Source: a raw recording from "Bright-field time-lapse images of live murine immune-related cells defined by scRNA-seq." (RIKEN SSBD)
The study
The depositors filmed single live mouse cells in bright field, then isolated each with an automated cell picker and profiled it by single-cell RNA sequencing, which gave its type. One set covers three cell lines (T cell, leukemia, hematopoietic progenitor), the other primary blood mononuclear cells (CD4+ T, CD8+ T and B cells).

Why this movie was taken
It is one of many recordings in a collection pairing label-free movies with sequencing-defined cell types. It shows one cell typed as the hematopoietic progenitor line, apparently imaged in a mixture of the three lines (inferred from the file name). Greyscale transmitted light, Nikon Ti2-E inverted microscope, 20x objective, one focal plane; brightness is optical contrast and depends on focus, not a reporter. 30 frames, 1 min apart, 0 to 29 min. The field is 32 x 32 µm, enlarged 4x to 0.08 µm per pixel, with fixed contrast and no averaging. The crop appears re-centred on the cell in each frame (inferred), so travel across the dish cannot be read. No treatment or stimulus is recorded; medium, temperature and substrate are unknown.

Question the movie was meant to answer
What do the outline, size and internal texture of this cell look like over 29 min, and do they change? The recording was not chosen for any event and may be uneventful.

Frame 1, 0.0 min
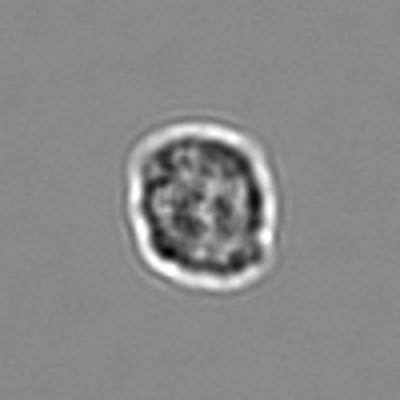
A hematopoietic progenitor is a non-adherent blood-forming cell, in this case from a mouse line. In progenitors generally, a large nucleus fills most of the cell, surrounded by a thin rim of cytoplasm with mitochondria, vesicles and many ribosomes that support growth and division. Beneath the plasma membrane, an actin-myosin cortex holds the cell round against its internal pressure. Where that cortex weakens or detaches, the membrane can bulge as a bleb; where actin polymerises, it pushes out a ruffle or protrusion. With no stimulus recorded, the movie probes this baseline behaviour: how far cortex and organelles remodel in half an hour in a cell whose identity was later read from its RNA.

At the start the cell is alone and compact, roughly 10 by 11 µm inside its bright refractive edge. The continuous edge suggests an intact membrane, and the cell has no tail or broad lamella that would mark it as polarised for crawling. Its cortex is not uniform, though: a small lobe projects at one lower corner, set off by a notch, probably a bleb or short ruffle. The coarse, mottled interior fits organelles lying over and around the nucleus, but without a label the nuclear boundary cannot be traced, and I see no cleavage furrow.

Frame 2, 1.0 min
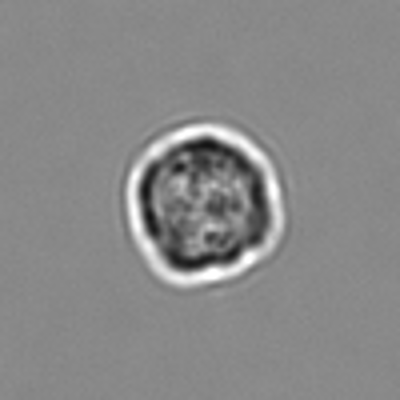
The progenitor remodels its edge within a minute, so its cortex is active even without a recorded stimulus. The small notched lobe at the lower corner is no longer recognisable. A broader, shallow bulge now occupies the adjacent flank, with the indentation below it rather than above. Simple turning in the plane would have kept the notch on the same side of the lobe, so the cell probably withdrew one protrusion and pushed out another, although rolling of this loosely held cell could also contribute.

The bulge looks smoother than the granular interior, as expected if cytosol or an actin meshwork fills it while larger organelles stay behind; bleb and ruffle remain equally possible. Elsewhere the cell becomes rounder and faintly angular at nearly unchanged overall size, favouring redistribution of cortical tension over swelling. The interior mottling is also rearranged, through organelle movement, cell rotation or a slight focus shift, which one plane cannot separate.

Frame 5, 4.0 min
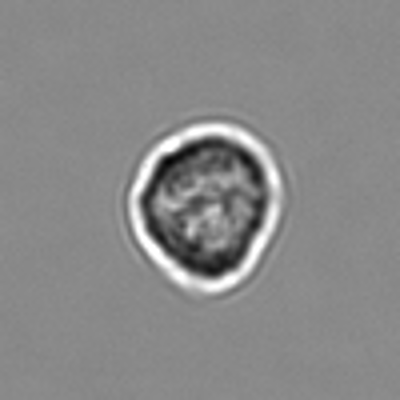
The progenitor keeps deforming and re-rounding its cortex, and by 4 min its whole body, not just a small patch of edge, has changed shape. The flank bulge flattens by 2 min, leaving the cell nearly round. By 3 min a sharp notch indents that flank and a faint small projection appears at the opposite upper edge. Both are gone a minute later, when the cell tapers broadly at its lower end with a blunt corner on one side.

Such short-lived features fit local cortical weakening or actin-driven pushing, followed by actomyosin pulling the membrane back. The taper lacks the narrow neck and clear cap of a classic bleb, so uneven cortical contraction probably squeezes the body into this form. Rolling of an already irregular cell remains possible. The modest lengthening comes without obvious overall enlargement, again arguing against swelling. One tapered frame does not establish stable front-rear polarity, and no cleavage furrow is visible.

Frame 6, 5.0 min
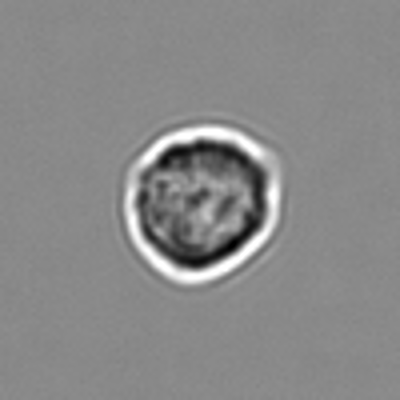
The progenitor turns within a minute, so much of the apparent loss of its taper is the same body seen at a new angle. Outline and organelle pattern both shift about 25–30° clockwise together, as expected if a loosely held cell rotates in the image plane. The turn is not the whole change: the taper also becomes shallower, and the body shortens by roughly 1 µm along its former long axis and widens slightly across it. Cortical tension has therefore probably evened out a little while the cell rotated. A slight tumble could look similar.

The cortex does not relax to a smooth sphere. The outline is polygonal, with a blunt lower point, a flattened flank and a small shoulder at the upper corner beside it, where the refractive edge weakens. That shoulder is probably a low bleb or thin ruffle, although membrane tilting out of the focal plane would also dim the edge.

The organelle pattern is partly retained once the turn is allowed for, so the interior has mostly been carried round and not reshuffled. Nothing suggests swelling, membrane rupture or division.

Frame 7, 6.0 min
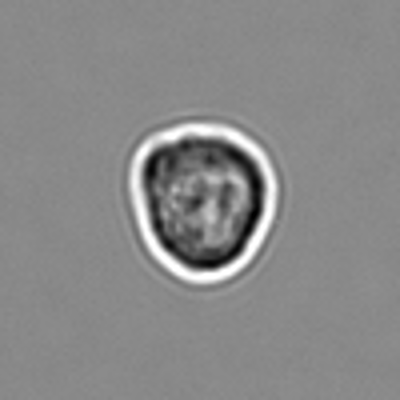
The progenitor tapers again toward its lower end, so its cortical tension is still unevenly distributed. The body narrows by under 1 µm while its length barely changes, giving a pear shape. That fits mild cortical contraction along the lower flanks, though a small tumble could also narrow the profile.

The shoulder at the upper corner is gone and its refractive edge is continuous again, consistent with actomyosin retracting a low bleb or ruffle. The opposite upper corner now rounds outward beside a shallow dent. Because these edge features do not shift together, simple in-plane turning cannot explain the change.

Inside, the organelle pattern clearly persists and turns back by about 20° counterclockwise, undoing most of the previous minute's rotation; two dark patches flanking a paler streak go with it, one of them now more upright. They may be nucleoli or overlying organelles. The outline does not follow this turn closely, which suggests that the periphery is deforming around a steadier core. The returning taper may hint at a preferred axis, but it does not yet establish stable polarity.

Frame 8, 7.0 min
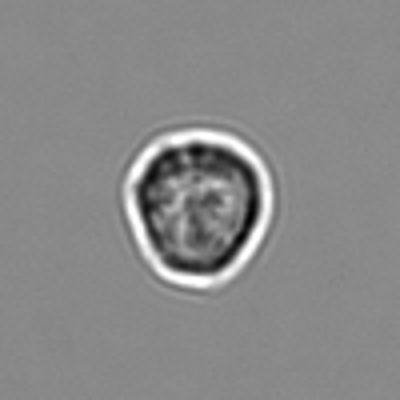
The progenitor keeps its tapered form but redistributes curvature around its edge, so the cortex is remodelling while the overall shape holds. The rounded upper corner flattens into a straight facet, and the widest point on that side now lies lower, at a blunt angle on the flank. The narrow end also becomes blunter. Length and width barely change, which fits a local shift in cortical tension that moves cytoplasm around without swelling. A small in-plane turn could shift the corner, but would not by itself flatten it or blunt the opposite end.

The refractive edge weakens at the flank angle and beside the narrow end, perhaps where low membrane folds or blebs form, though tilting out of focus would look similar.

The two dark patches and pale streak from 6 min can no longer be matched with confidence, which weakens my suggestion that the core was more stable than the periphery; organelle movement, rolling or focus could have rearranged the pattern. The persisting taper modestly supports a preferred axis, not yet migratory polarity.

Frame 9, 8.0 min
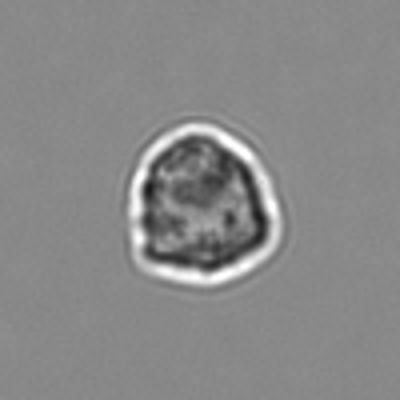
The progenitor reverses its taper within a minute: the formerly narrow lower end is now broad with two corners, while the upper end has narrowed to a rounded apex. Overall length and width barely change, so cytoplasm has probably been redistributed as cortical tension rose near the top and eased below. No swelling is needed. A large turn or tumble of the loosely held, roughly triangular cell could also swap the ends, and one plane cannot exclude it. Either way, the preferred axis I suggested at 6 and 7 min now looks unsupported.

Rigid in-plane turning alone does not readily explain the new blunt point between the lower corners or the straightened, unevenly bright flank, which suggest local cortical folding or small membrane bulges. Inside, a broad dark area lies toward the narrower end, with a compact dark spot nearer the opposite flank. They could be nuclear structure or overlying organelles, and I cannot match them to earlier patches. The cell shows no cleavage furrow or rupture.

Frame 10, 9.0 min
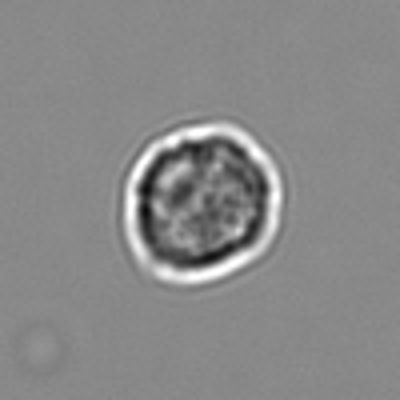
The progenitor loses its reversed taper and rounds up within a minute, so the narrow upper end at 8 min was another brief shape and not a lasting front or rear. The upper part broadens and the lower corners and blunt point smooth out, while length stays about the same and width grows by only about a quarter of a micrometre. This fits cortical tension evening out so that cytoplasm spreads back into the narrowed end. In-plane turning could not make a triangular outline round, but a tumble that presents a different profile could.

Rounding is incomplete: a low upper bulge sits between two shallow dents, and the opposite lower flank is flattened, so the cortex probably still carries uneven tension. The beaded edge beside one dent may be folded membrane, left by retraction.

The broad dark area is replaced by a compact oblong patch near one flank and finer mottling elsewhere. One small spot lies almost where the 8-min spot did, but similar neighbours make that match uncertain.

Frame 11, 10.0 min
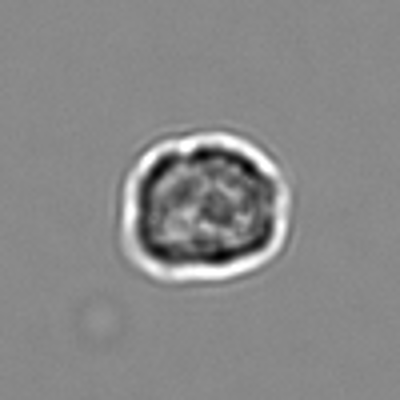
The progenitor squashes its rounded body into a broader, shorter shape within a minute, so the rounding at 9 min was also transient. It shortens by about 1 µm across the former long axis and widens by 0.7–0.9 µm. Its projected area barely changes, which fits cytoplasm redistributed under uneven cortical tension and needs no swelling, although a tumble could also foreshorten it.

For once, edge features probably carry over. The two dents flanking the upper bulge remain, and one keeps its bright bead, now sharper. Both sit slightly further clockwise, so a small in-plane turn probably accompanies the deformation; their persistence suggests a cortical fold lasting at least a minute. Below the other dent, the flank bows outward with a dimmer refractive edge, perhaps a low bleb or ruffle, or membrane tilting out of focus.

The oblong dark patch and neighbouring pale streak also appear to persist, blurred, while a larger dark area emerges centrally. This favours partial retention of the interior, but nuclear structure and overlying organelles remain indistinguishable.

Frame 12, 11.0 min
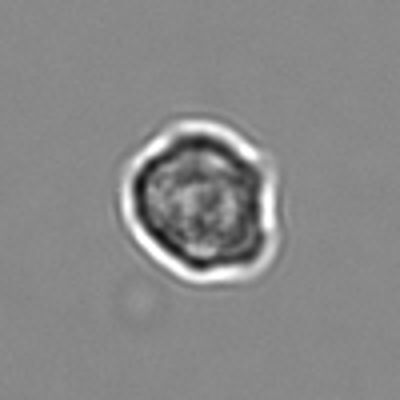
The progenitor turns about 50° clockwise in the image plane within a minute, carrying its outline and much of its interior round together. Its squashed form is therefore largely kept: it remains roughly 1.15 times longer than wide, and what looks like lengthening across the compressed axis is mainly the long axis swinging to an oblique position. A turn this large suggests that the cell is loosely held. Its projected area stays similar, so nothing points to swelling.

The cortex also deforms on top of the turn. The lower lobe, with its dim refractive edge, lies about where the turn would carry the flank that bowed outward at 10 min, so it is probably the same bulge. Above it the flank has become straight to slightly concave, with a small, dim-edged shoulder higher up. Actomyosin may have drawn in the middle of this flank while pressure pushed membrane out on either side. The lobe is broad and has no narrow neck, so a low bleb, a ruffle or simple cortical bulging all remain possible.

The sharp bead has opened out. The interior pattern, including the central dark area, matches that at 10 min after the same turn, which supports the retention suggested then.

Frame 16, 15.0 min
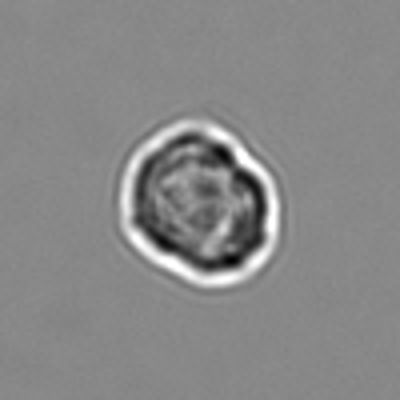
The progenitor first relaxes, then folds its cortex again. By 12 min the concave flank fills out and its lower lobe and shoulder merge into the contour. A small, notched upper bulge persists through 13 min, then flattens by 14 min as the lower edge becomes finely scalloped. Between 14 and 15 min, a sharp notch cuts into the upper flank, making the neighbouring edge a rounded lobe. Local actomyosin contraction probably draws the notch inward, although outward bulging beside it could contribute. Overall size barely changes.

Two dark patches, 2–3 µm apart, can be followed near the centre from 12 to 14 min and probably to 15 min. The pair turns modestly clockwise at first and draws slightly closer together, so it is not rigid in this plane. The patches could be nucleoli or overlying organelles. Their persistence makes major rolling unlikely here, so these shape changes are mostly real cortical deformation around a steadier core, reviving the idea I weakened at 7 min.

A shallow dent lies opposite the notch, but without elongation or separating chromosomes this is not evidence of cleavage.

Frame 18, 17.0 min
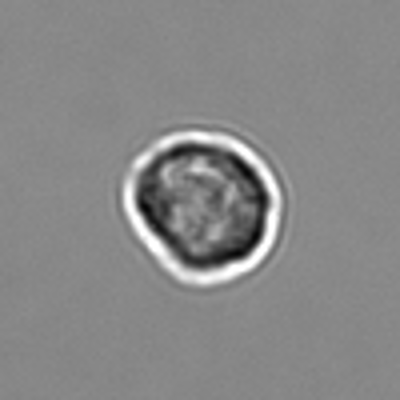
The progenitor releases its cortical fold: the sharp notch opens into a shallow facet by 16 min, and the flank is smoothly convex by 17 min. Local actomyosin contraction probably eased, letting internal pressure push the membrane back out, although collapse of the neighbouring lobe would contribute. Because the notch opened rather than deepened, it was not an early cleavage furrow.

The cell also shortens by roughly 1 µm, mostly in the first minute, with little change in width. Its profile is about 8% smaller, so cytoplasm may have shifted into the unseen depth; real volume loss cannot be judged from one plane. Between 16 and 17 min, the opposite lower flank straightens and the adjacent lower edge becomes shallowly wavy, suggesting that uneven tension has moved elsewhere.

The two central patches break into finer mottling at 16 min and cannot be followed securely, through focus change, organelle movement or partial rolling. The finer pattern is then largely kept to 17 min, turned by about 15° clockwise, so the core is again steadier than the edge over that minute.

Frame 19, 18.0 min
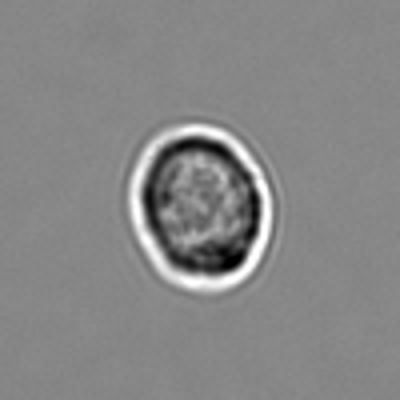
The progenitor draws itself into a smoother oval within a minute while turning by roughly 20–35° clockwise. Part of its extra length toward the upper and lower ends is therefore the long axis swinging upright, but the cell also truly becomes more oval in profile, from about 1.1 to 1.2 times longer than wide. Its projected area hardly changes, so mild contraction of the cortex along the flanks probably pushes cytoplasm toward both ends, although a tumble could present a similar profile. The polygonal corners and wavy lower edge largely smooth out, suggesting that cortical tension is more even locally. A slight bend with a thinner refractive edge remains on the upper flank, perhaps a small fold or low bulge.

Inside, the mottled pattern from 17 min is partly retained and turned clockwise with the cell, while a dark, coarse crescent appears against the lower end. The nucleus may sit toward the upper end, with organelles gathered below it, but tilt or focus could also darken that end. Neither a waist nor a cleavage furrow accompanies the elongation, and one oval frame does not establish polarity.

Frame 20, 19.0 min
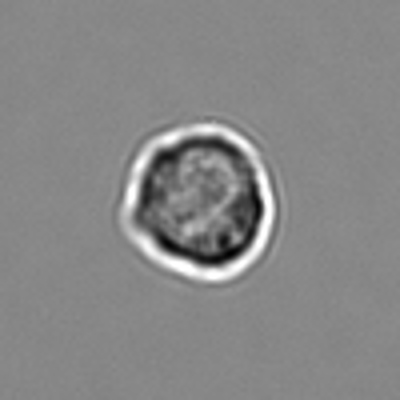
The progenitor gives up its oval within a minute, so the elongation at 18 min was another passing shape. It shortens and widens by somewhat under 1 µm each way at similar projected area, as expected if flank contraction eases and cytoplasm flows back sideways, though a tumble could contribute. A blunt corner now juts from the lower flank, where the refractive edge is dim and broad, above a newly straightened edge. Cortex probably yields there, forming a low bleb or ruffle while neighbouring membrane tightens, although tilt would also dim the edge. A shallow dent appears higher on the same flank, while the bend on the opposite side smooths out.

Inside, the dark crescent thins and resolves into separate spots, one about 1 µm across, which fits clustered vesicles or other organelles. A pale curved border now separates them from finer mottling above. This modestly supports a nucleus toward the upper end, but the border could also come from overlying organelles or focus.

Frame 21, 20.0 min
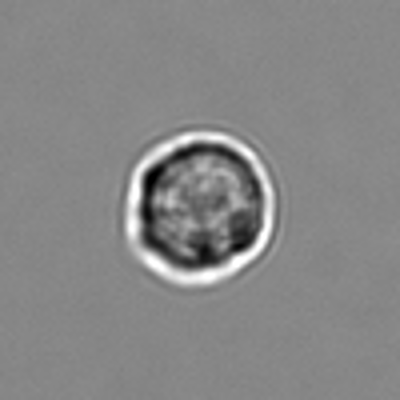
The progenitor blunts the corner on its lower flank within a minute, but does not fully take it back. The corner loses about half its prominence, and the dim stretch of edge that marked it now lies a little further toward the lower end, while its former site brightens and the flank above becomes straight. This fits actomyosin reassembling under one side of a low bleb, or pulling in a ruffle, while weak cortex persists or spreads beside it. The neighbouring lower edge changes from straight to convex, while the opposite lower flank flattens with a slight dent, so uneven cortical tension has moved around the cell again. The profile shrinks by about 0.5 µm or less each way, too little to call volume loss.

Inside, a dark wedge now meets the lower edge and a broader dark patch lies beside the flattened flank. These are probably the organelle cluster from 19 min, since the interior pattern as a whole has turned about 20° clockwise. The corner shifted the opposite way, so edge and core moved independently. The pale curved border has broken up, which weakens my reading of it as a nuclear boundary; dark material still favours the lower side, but focus or partial rolling could also rearrange it.

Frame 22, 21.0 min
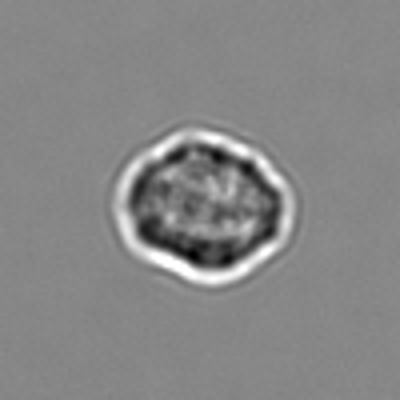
The progenitor spreads sideways by roughly 2.5 µm within a minute while its height in the image barely changes, so its projected area grows by about a seventh. This is the largest one-minute change in profile so far, and redistribution within the visible plane alone cannot explain it. It starts from one of the smallest profiles of the recording, however, and ends only slightly above those at 12 and 15 min. Cytoplasm has probably moved in from the unseen depth as the cell flattened, or a tumble now presents a longer profile. Real swelling seems less likely, because it should smooth the cortex, and the outline has instead become angular, with shallow dents between low bulges.

The two sides bow outward with a dimmer refractive edge, fitting thinner margins where the cortex yields or actin pushes, while the dented edges between them may be held in by actomyosin. Dark material still lines the lower side, now as separate spots below a pale band, but the wedge and flank patch from 20 min cannot be matched securely. The cell shows no waist or cleavage furrow.

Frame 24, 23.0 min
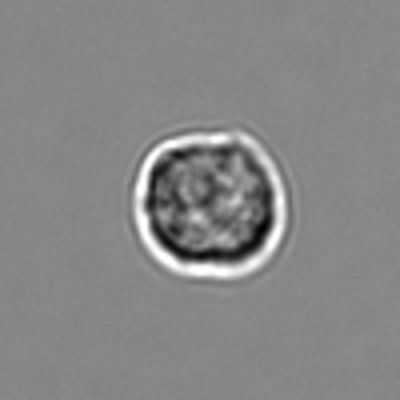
The progenitor withdraws its sideways spread over two minutes, so the flattening at 21 min was reversible and not the start of adhesion and spreading. Its width falls by roughly 1 µm and then by about 1.5 µm, while its height drops by less than 1 µm, mostly in the second minute. The smaller profile suggests that cortical tension pulls the thin margins in and returns cytoplasm to the unseen depth, although a tumble could present a shorter profile. This quick return further weakens swelling as the cause.

The cortex smooths unevenly. By 22 min most dents fill out, but a small beaded notch forms on the lower flank, probably folded membrane left by retraction. It is gone by 23 min, when a small, dim-edged point projects at an upper corner, perhaps a low bleb or ruffle.

Dark material along the lower side is reduced to a thin rim, and a pale rounded area about 3 µm across appears in the upper interior. It could be nuclear structure, a vacuole or overlapping organelles.

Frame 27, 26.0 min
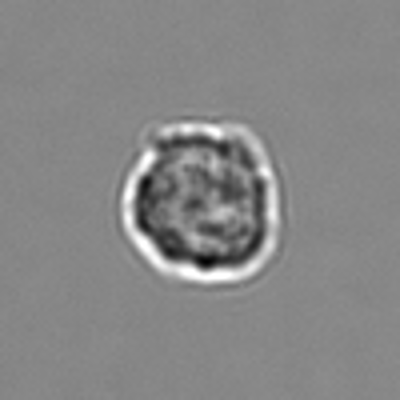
The progenitor now pushes out bleb-like lobes at successive sites, the clearest signs of blebbing so far. At 24 min it lengthens by about 1 µm, and its refractive edge breaks on one lower flank beside a faint projection. By 25 min the cell has turned about 30° clockwise, which swings its long axis and accounts for most of the apparent shortening, and a smooth, dim-edged lobe occupies the nearby lower corner. That lobe is gone by 26 min, when a similar lobe, roughly 5 µm across, fills the opposite upper corner between two bright beads. Cortex probably weakens or detaches between these beads, letting pressure drive cytosol outward, while actomyosin retracts the older lobe. Another broken edge, with a faint projection, at the other upper corner may be a smaller bleb or tilted membrane.

The profile grows by about 12% between 25 and 26 min, nearly as much as at 21 min, so cytoplasm probably also came from the unseen depth; a ruffle or tumble remains possible.

The pale rounded area is carried round with the turn through 25 min, when a darker rim partly surrounds it. By 26 min it cannot be recognised, leaving nuclear structure or vacuole unresolved.

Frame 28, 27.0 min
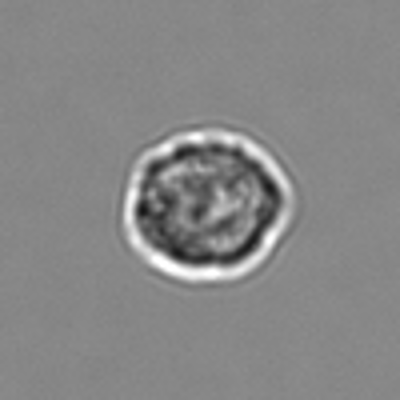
The progenitor retracts its upper-corner lobe within a minute and bulges at a new site, continuing the succession of bleb-like protrusions. The former lobe's edge becomes a bright, nearly straight slope, consistent with cortex reassembling and actomyosin pulling membrane in. The broken edge at the opposite upper corner becomes continuous but stays dim along a shallow shoulder, so that site has probably not fully recovered. A blunt, dim-edged point now projects lower on the same flank as the former lobe, above a bright dent. Pressure probably pushes weakened cortex out there, although the older lobe could have shifted along the edge, or a ruffle could be forming.

The cell widens by roughly 1 µm and shortens by nearly as much at similar projected area, so redistributed cytoplasm suffices without swelling.

A central dark spot, an adjacent pale streak and a dark bar below them persist from 26 min, and the whole interior pattern turns about 25° counterclockwise while the protrusion site moves clockwise. Simple in-plane turning cannot explain both. This again favours edge remodelling around a steadier core, whether these features are nuclear or overlying organelles.

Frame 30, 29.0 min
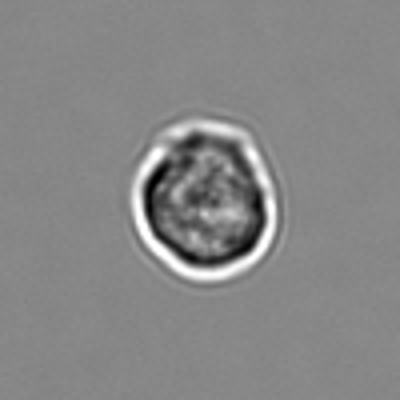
The progenitor ends the recording still cycling protrusions, with contraction now smoothing most of its cortex while one end bulges. By 28 min it has withdrawn the blunt flank point, and a broad, dim-edged lobe fills the opposite upper corner, close to the shoulder that has stayed dim since 26 min, while small points project from the lower edge. This weak site may therefore have lasted about three minutes. A minute later the points are gone, the lower body is smoothly rounded, and a low cap about 7 µm across covers the upper end, with its edge broken at one shoulder. Outline and interior together have turned about 20° clockwise, so the cap probably includes the 28-min lobe carried round and broadened. Actomyosin probably tightens the sides and drives cytosol under weakened cortex there, although a ruffle or tumble remains possible. The cell narrows by about 2 µm over these two minutes and lengthens by about 1 µm or less; its profile, roughly 10% smaller, does not establish volume loss.

A central dark patch and adjoining pale streak probably persist, supporting a steadier core. Across 29 min, then, the cell repeatedly turns and reshapes without lasting polarity, sustained swelling, rupture or division; this cap is too recent to count as a stable front.

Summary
A hematopoietic progenitor is known to keep its rounded form by balancing internal pressure against a contractile actin-myosin cortex. In this cell the balance seems to shift from minute to minute without any recorded stimulus. A small lobe present at 0 min is gone by 1 min. The body tapers at 4 min, tapers again at 6–7 min and reverses its taper at 8 min. A sharp cortical fold at 15 min opens by 17 min, so it was not a cleavage furrow. The cell becomes oval at 18 min, spreads sideways at 21 min, enlarging its profile by about a seventh, and withdraws by 23 min. From 24 to 29 min, bleb-like lobes come and go, ending with a low cap. The cell also turns in the image plane: about 50° between 10 and 11 min, and probably 20–35° into 5, 18, 25 and 29 min, when outline and interior shift together. Part of the apparent lengthening and shortening is therefore rotation. Actomyosin contraction and local cortical weakening probably drive the rest, but no label shows either, and tumbling could contribute. The cell shows no lasting polarity, division or rupture.

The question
The cell is compact, roughly 10–11 µm across inside its refractive edge, and coarsely mottled. Its outline changes repeatedly: notched at 0 min, tapered at 7, folded at 15, nearly round at 20 and capped at 29. Its profile stays between about 80 and 91 µm², rising and falling by up to a seventh: it is large at 0, 12, 15, 21 and 26 min and small at 2, 7, 20 and 29 min, with no sustained growth or shrinkage. The interior pattern can be recognised from one minute to the next in about half of the intervals, often after a turn, but is usually lost within three to four minutes. The movie answers clearly for outline, but only partly for size and texture. One focal plane cannot give volume, separate nucleus from organelles, or fully distinguish remodelling from rolling and focus change.

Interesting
1. Bleb-like lobes appear at several sites from 24 to 29 min, some between bright beads, and one weak upper shoulder may persist from 26 min. In other cells blebs expand in 10–30 s and retract over 1–2 min (PMC4632591), so one frame a minute misses expansion. I am confident most lobes are brief, moderately confident they are blebs. Two other cells of this line in the same collection bulge more strongly, one with a necked, bleb-like lobe. Imaging membrane and F-actin every second would separate blebs, initially poor in actin (PMC2994655), from actin-filled ruffles; myosin inhibition should suppress blebs.

2. The profile widens by about 2.5 µm at 21 min and returns by 23 min; its area rises almost as much at 26 min. This could be an abortive attempt to flatten or adhere, or a tumble. The profile change is clear, its cause uncertain. Fast three-dimensional imaging would measure volume, and adhesive versus non-adhesive substrates would test attachment.

3. The core sometimes moves differently from the edge. From 5 to 6 min and 26 to 27 min the interior turns 20–25° counterclockwise while the outline reshapes otherwise, and two central patches persist from 12 to 14 min, probably to 15. This suggests a stiffer nucleus inside a pliable periphery. Confidence is moderate that a pattern persists, low that it is the nucleus. DNA and nucleolar dyes would identify it and reveal any rolling.

